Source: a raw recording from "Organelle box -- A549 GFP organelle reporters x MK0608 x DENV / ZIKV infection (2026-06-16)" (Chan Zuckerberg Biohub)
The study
Live human A549 lung adenocarcinoma cells, each well with one GFP organelle marker and one mCherry virus reporter, are filmed with or without dengue or Zika virus, and with MK-0608 (an inhibitor of viral genome replication) or its solvent DMSO.

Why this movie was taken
It is one of 9 fields of well B6, uninfected with 30 µM MK-0608, a drug-only control. The collection compares this marker in uninfected and Zika-infected wells, each with drug or DMSO. Top left: GFP-tagged G3BP1, a stress-granule marker. Top right: label-free phase, one plane. Bottom left: mCherry pAL17, a ZIKV translocation sensor; from general knowledge, such sensors are anchored in the endoplasmic reticulum and move into the nucleus when cut by the viral protease. Bottom right: merge, GFP green, mCherry magenta. Spinning-disk confocal, 0.353 µm per pixel. Only 4 frames, at 0, 6, 12 and 18 h after the first, so cells can move, divide or detach unseen. When drug was added is not stated. GFP is a maximum projection that may miss part of the cell depth. Fluorescence has gamma 0.7 and fixed contrast, and can saturate; no bleaching, drift or focus correction. Fields may overlap.

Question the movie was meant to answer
In uninfected cells given MK-0608, how do G3BP1 and sensor distribution, and the cells' number and shape, compare across 18 h?

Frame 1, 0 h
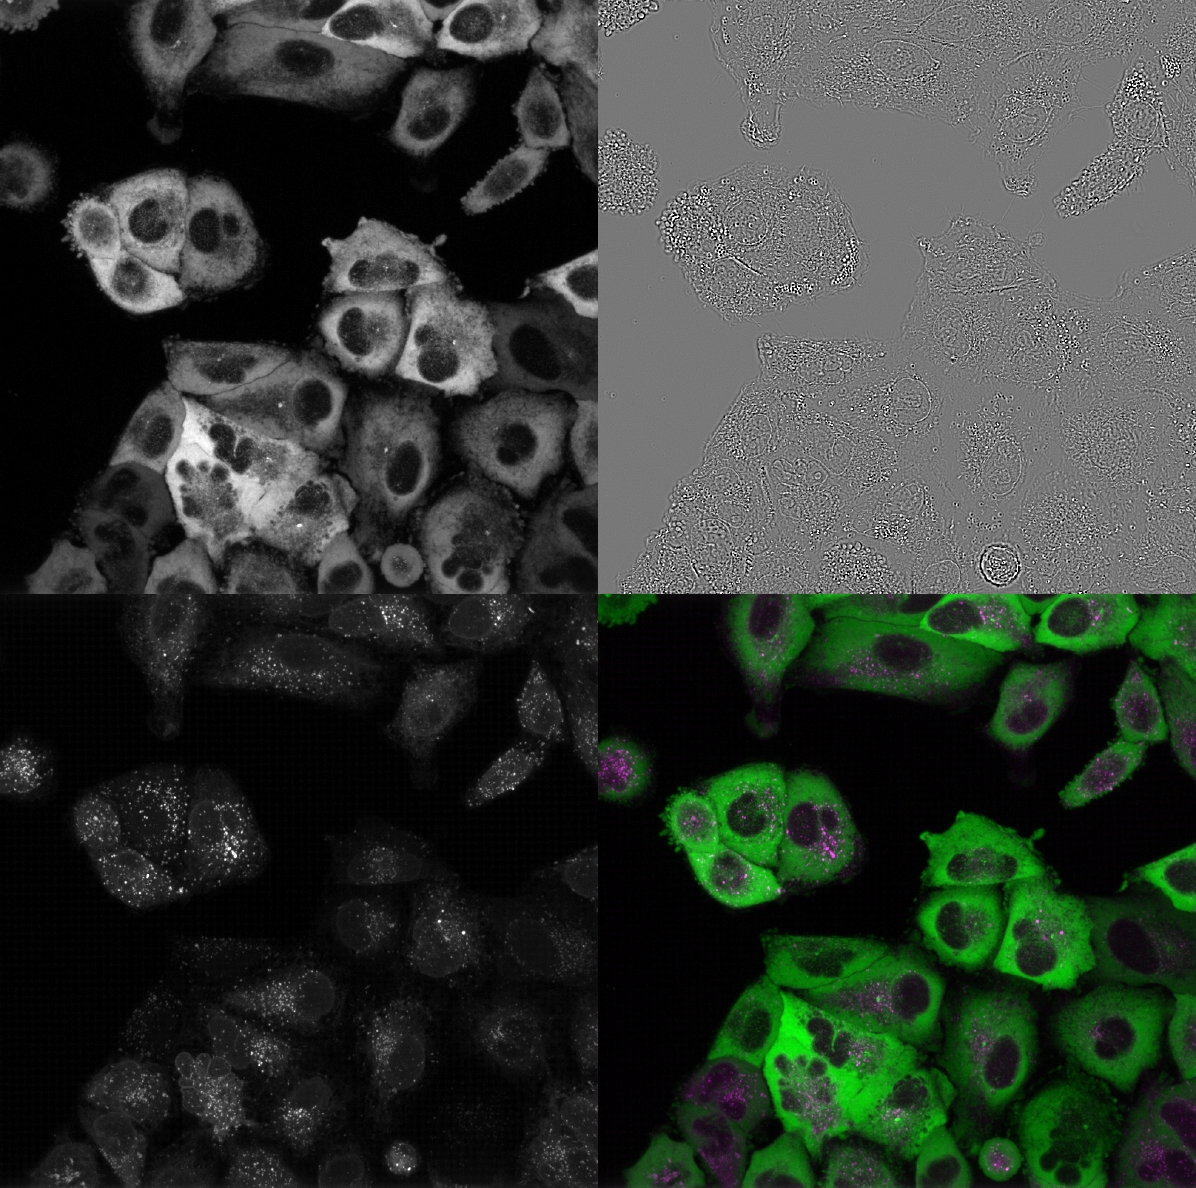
These A549 lung carcinoma cells carry GFP-G3BP1, an RNA-binding protein that normally stays dispersed in the cytoplasm. When translation initiation stalls and mRNAs leave polysomes, G3BP1 helps condense them into stress granules. The second reporter, the mCherry sensor, should stay tethered to the ER until the Zika protease cuts it and sends the fluorescent fragment into the nucleus. MK-0608 is a nucleoside analogue aimed at the viral polymerase. With no virus here, the cells test whether the drug alone provokes stress, sensor release or cell loss.

At this first time point, G3BP1 fills the cytoplasm smoothly and is largely kept out of the nuclei. Roughly a third of the cells hold one or two small bright specks, mostly beside the nucleus, but none shows the many large granules of a strong stress response. Expression varies widely between neighbours. The sensor marks faint nuclear rims, as expected for an ER-linked protein, plus many puncta beside the nuclei, possibly lysosomes or aggregates. Some nuclei carry a weak haze, which sets the protease-free baseline.

Most cells are spread in patches that cover about 62% of the field, separated by open substrate. Several have lobed or multiple nuclei, most strikingly the G3BP1-bright cells in the lower patch, suggesting earlier faulty divisions or fusion. One small rounded cell still keeps G3BP1 out of a round central region, probably an intact nucleus, so it is more likely poorly attached or dying than in mitosis.

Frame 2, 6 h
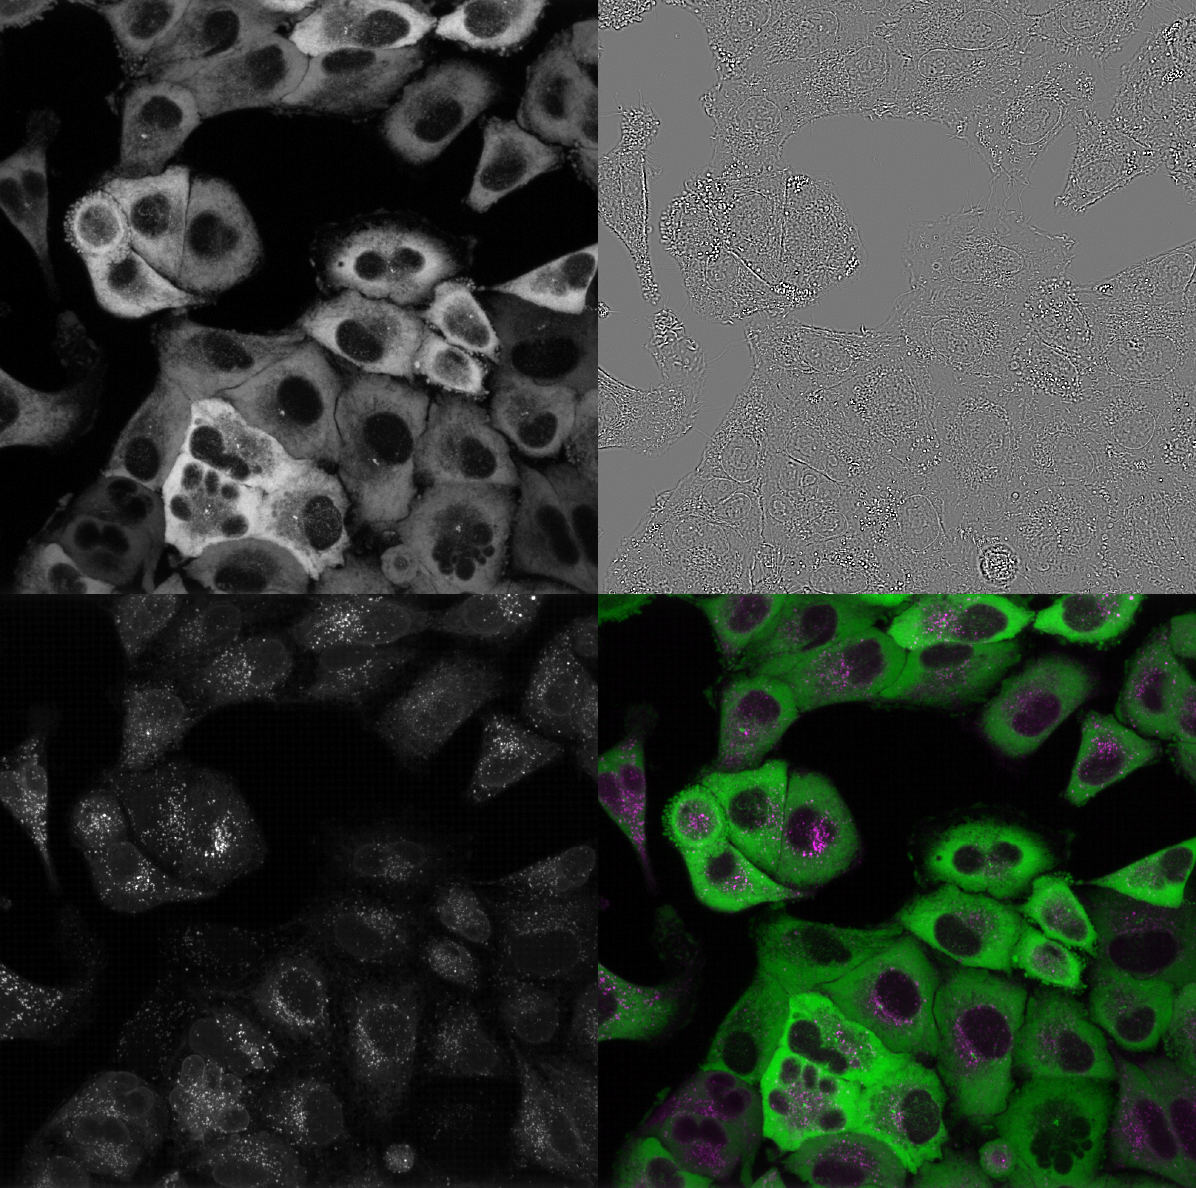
The drug-treated cells stay attached, motile and apparently able to divide, without mounting a stress-granule response. G3BP1 remains smoothly cytoplasmic, with only isolated specks, so there is no sign of widespread translational arrest. The sensor still outlines nuclei and sits in puncta beside them, with no clear nuclear build-up, as expected without viral protease.

Two small, G3BP1-bright neighbours now lie where one larger bright cell sat, probably daughters of a division missed between frames. The cell above them has flattened, spreading a thin margin around two rounded nuclear profiles; its nucleus was already two-lobed at 0 h. Along the upper gap, two cells with a sharp border replace one wide cell, perhaps another division. Elsewhere, cells migrate into open substrate: one from the upper patch now touches the four-cell island, and elongated cells occupy the side that was mostly empty. Cell cover rises from about 62% to 70% of the field.

The multinucleate cells persist, so their abnormal nuclei are not quickly lethal. The small round cell also remains, slightly smaller and dimmer in both reporters, still with a round central G3BP1-poor region. Six hours is long for a normal mitosis, so a dying or poorly attached cell is now likelier.

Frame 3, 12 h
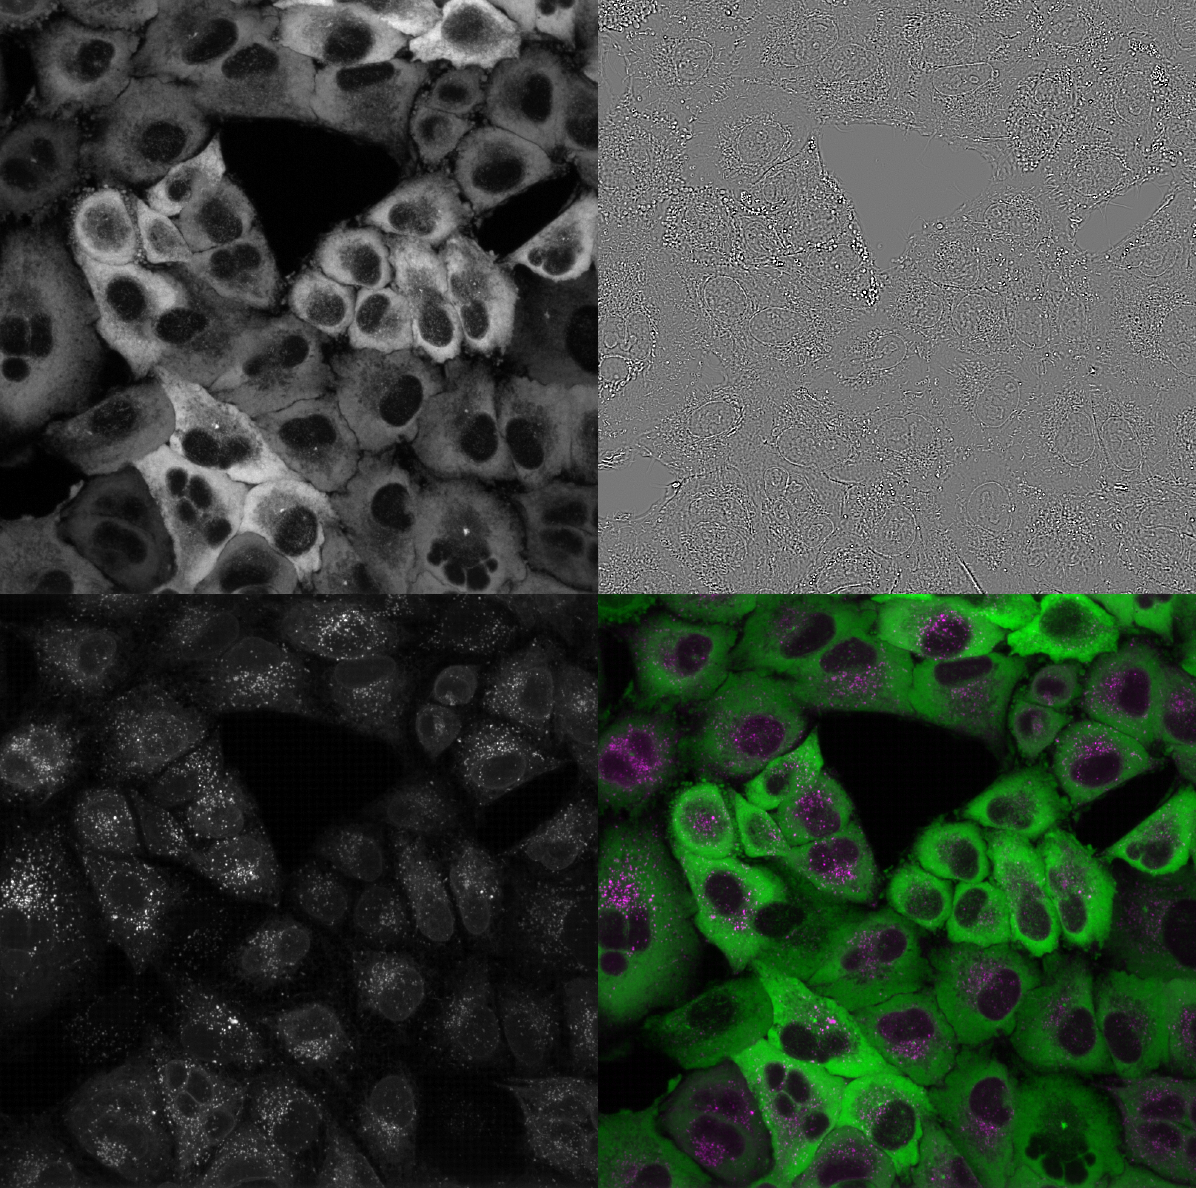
The drug-treated population is still growing, so 30 µM MK-0608 is not visibly blocking the cell cycle over this interval. The G3BP1-bright group beside the remaining gap goes from four cells to six, mostly compact. No cell there now has two widely separated nuclear profiles, so the one that did at 6 h has probably divided or drawn its nuclear lobes together; it was two-lobed at both 0 and 6 h, far too long for a normal cytokinesis. Near the upper patch, two small neighbours replace one oval cell, probably its daughters. The four-cell island also holds more cells, about six, through division, arrivals or both. Growth and migration have closed much of the open substrate, raising cell cover from about 70% to 89% of the field.

G3BP1 stays diffuse, apart from small specks such as one in the many-lobed cell, so there is still no stress-granule response. The sensor keeps its rims and perinuclear puncta, with no clear nuclear gain.

Multinucleate cells persist, and another large one now occupies the left margin. The small round cell is gone from its place, consistent with detachment, though its loss was not seen.

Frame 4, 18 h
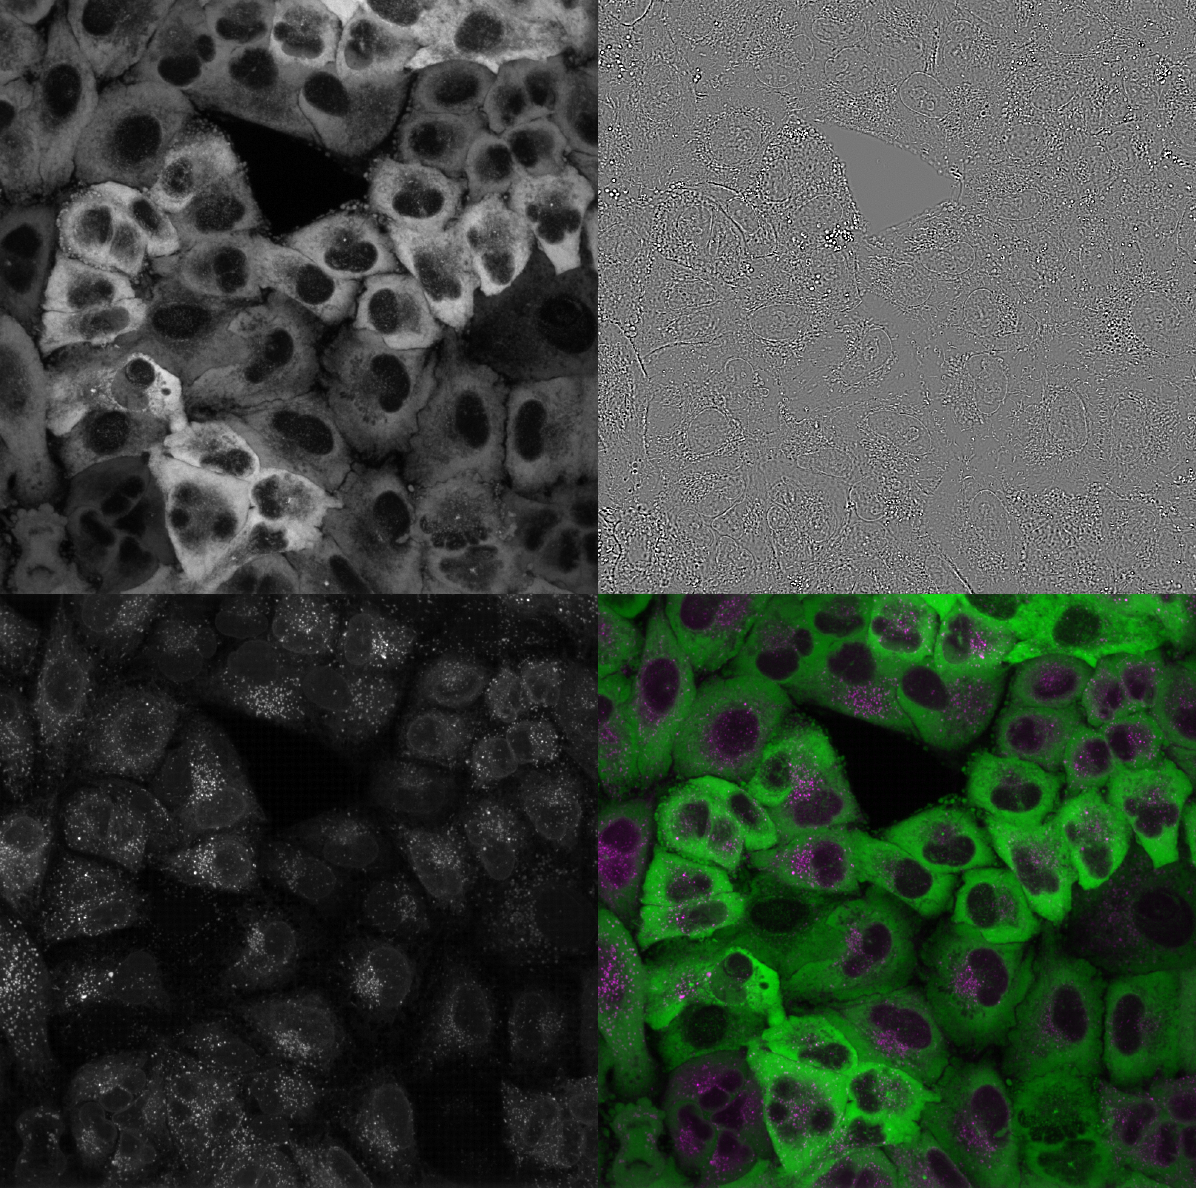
The drug-treated cells keep moving and dividing, so over 18 h MK-0608 causes neither visible stress granules nor broad cell loss. One cell at the lower left edge is caught in late anaphase: two parallel chromosome plates, seen as bars free of G3BP1, lie about 14 µm apart while its waist narrows. The sensor draws no nuclear rim around them, as expected while the envelope is dismantled. The many-lobed cell's place now holds two groups of nuclei, each with its own G3BP1 speck and both almost free of sensor, as that cell was, so it too may have divided. Elsewhere, compact cells have replaced larger ones beside the two small neighbours near the upper patch, and a bright cell on the left appears to have become two with a sharp border.

Cells have closed the small gap on the right and shrunk the central one, reaching about 94% cover. The six-cell G3BP1-bright group has loosened into a strand bordering it.

G3BP1 remains diffuse, and the sensor keeps its perinuclear puncta without a nuclear shift. One bright cell has pulled sideways from the lower patch, leaving a thin tail. It holds a dark, nucleus-sized body beside a paler oval edged with fine G3BP1 grains, possibly a leaking nuclear lobe or an engulfed neighbour, plus small vacuole-like holes. This looks local. Only the DMSO control can reveal a mild slowing of growth.

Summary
G3BP1 stays dispersed in the cytoplasm while mRNAs are being translated and condenses with them when initiation stalls. The sensor should stay on the ER unless the Zika protease cuts it. These uninfected, drug-treated cells supplied neither trigger strongly. From 0 to 18 h, G3BP1 remains smooth, with small specks that do not become more numerous, and the sensor keeps nuclear rims and perinuclear puncta.

The population itself changes more. At 0 h, cells sit in patches covering about 62% of the field. By 6 h, they have migrated into open substrate, and two small G3BP1-bright neighbours have replaced one larger cell, probably after a division. By 12 h, that bright group has grown to six cells and cover has reached about 89%. By 18 h, only a central gap remains, the bright group has loosened into a strand beside it, and compact cells have appeared elsewhere. One cell is caught in late anaphase at 18 h; the other divisions fell between frames and are inferred. A small round cell, slightly dimmer at 6 h, was gone by 12 h. Multinucleate cells persist throughout.

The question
This movie partly answers it. All four frames show diffuse cytoplasmic G3BP1 without a sustained stress-granule response, although granules that formed and dissolved between frames would be missed. Compact specks number about 20 at 0 h and 13 at 18 h; in a Zika-infected DMSO field of the same collection they rise from about 25 to over 400, so the marker can respond. The sensor shows no clear shift into nuclei here, whereas it fills most nuclei in that infected field by 18 h; the weak haze here is a baseline. Cells rise from roughly 40 to 60 and cover from 62% to 94%, through division plus migration, with no broad loss. Many become more compact as the layer closes, while others stay large or multinucleate, and one is distorted at 18 h. Two uninfected DMSO fields also close, to about 98%, and contain lobed nuclei too, so the drug need not cause them. A few fields cannot exclude a mild slowing of growth; counts across all matched wells are needed.

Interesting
The multinucleate cells may keep dividing. The many-lobed cell carries clustered nuclear profiles and a G3BP1 speck from 0 to 12 h, the speck brightest at 12 h. At 18 h its place holds two nuclear groups, each with a speck and both nearly sensor-free, as it was. A division of this polyploid cell is likely but not certain, because it lies at the field edge. The specks could be aggregates near centrosomes. Frequent imaging with DNA and centrosome markers, against DMSO, would test both ideas.

G3BP1-bright cells stay together as their group grows from three to six, suggesting that daughters inherit expression level. This is moderately likely, though cells could also have arrived. Lineage tracking every 10 minutes would test it, and adding arsenite would show whether bright cells form granules more readily.

Sensor puncta persist without virus, appear in DMSO cells too, and vary between regions with no detectable relation to G3BP1 brightness. They could be lysosomes holding mCherry from sensor turnover, since mCherry keeps fluorescing in lysosomes [PMC3931630]. I am fairly sure they are virus-independent, but not of their identity. A lysosomal dye, bafilomycin and mCherry immunoblots would test it.

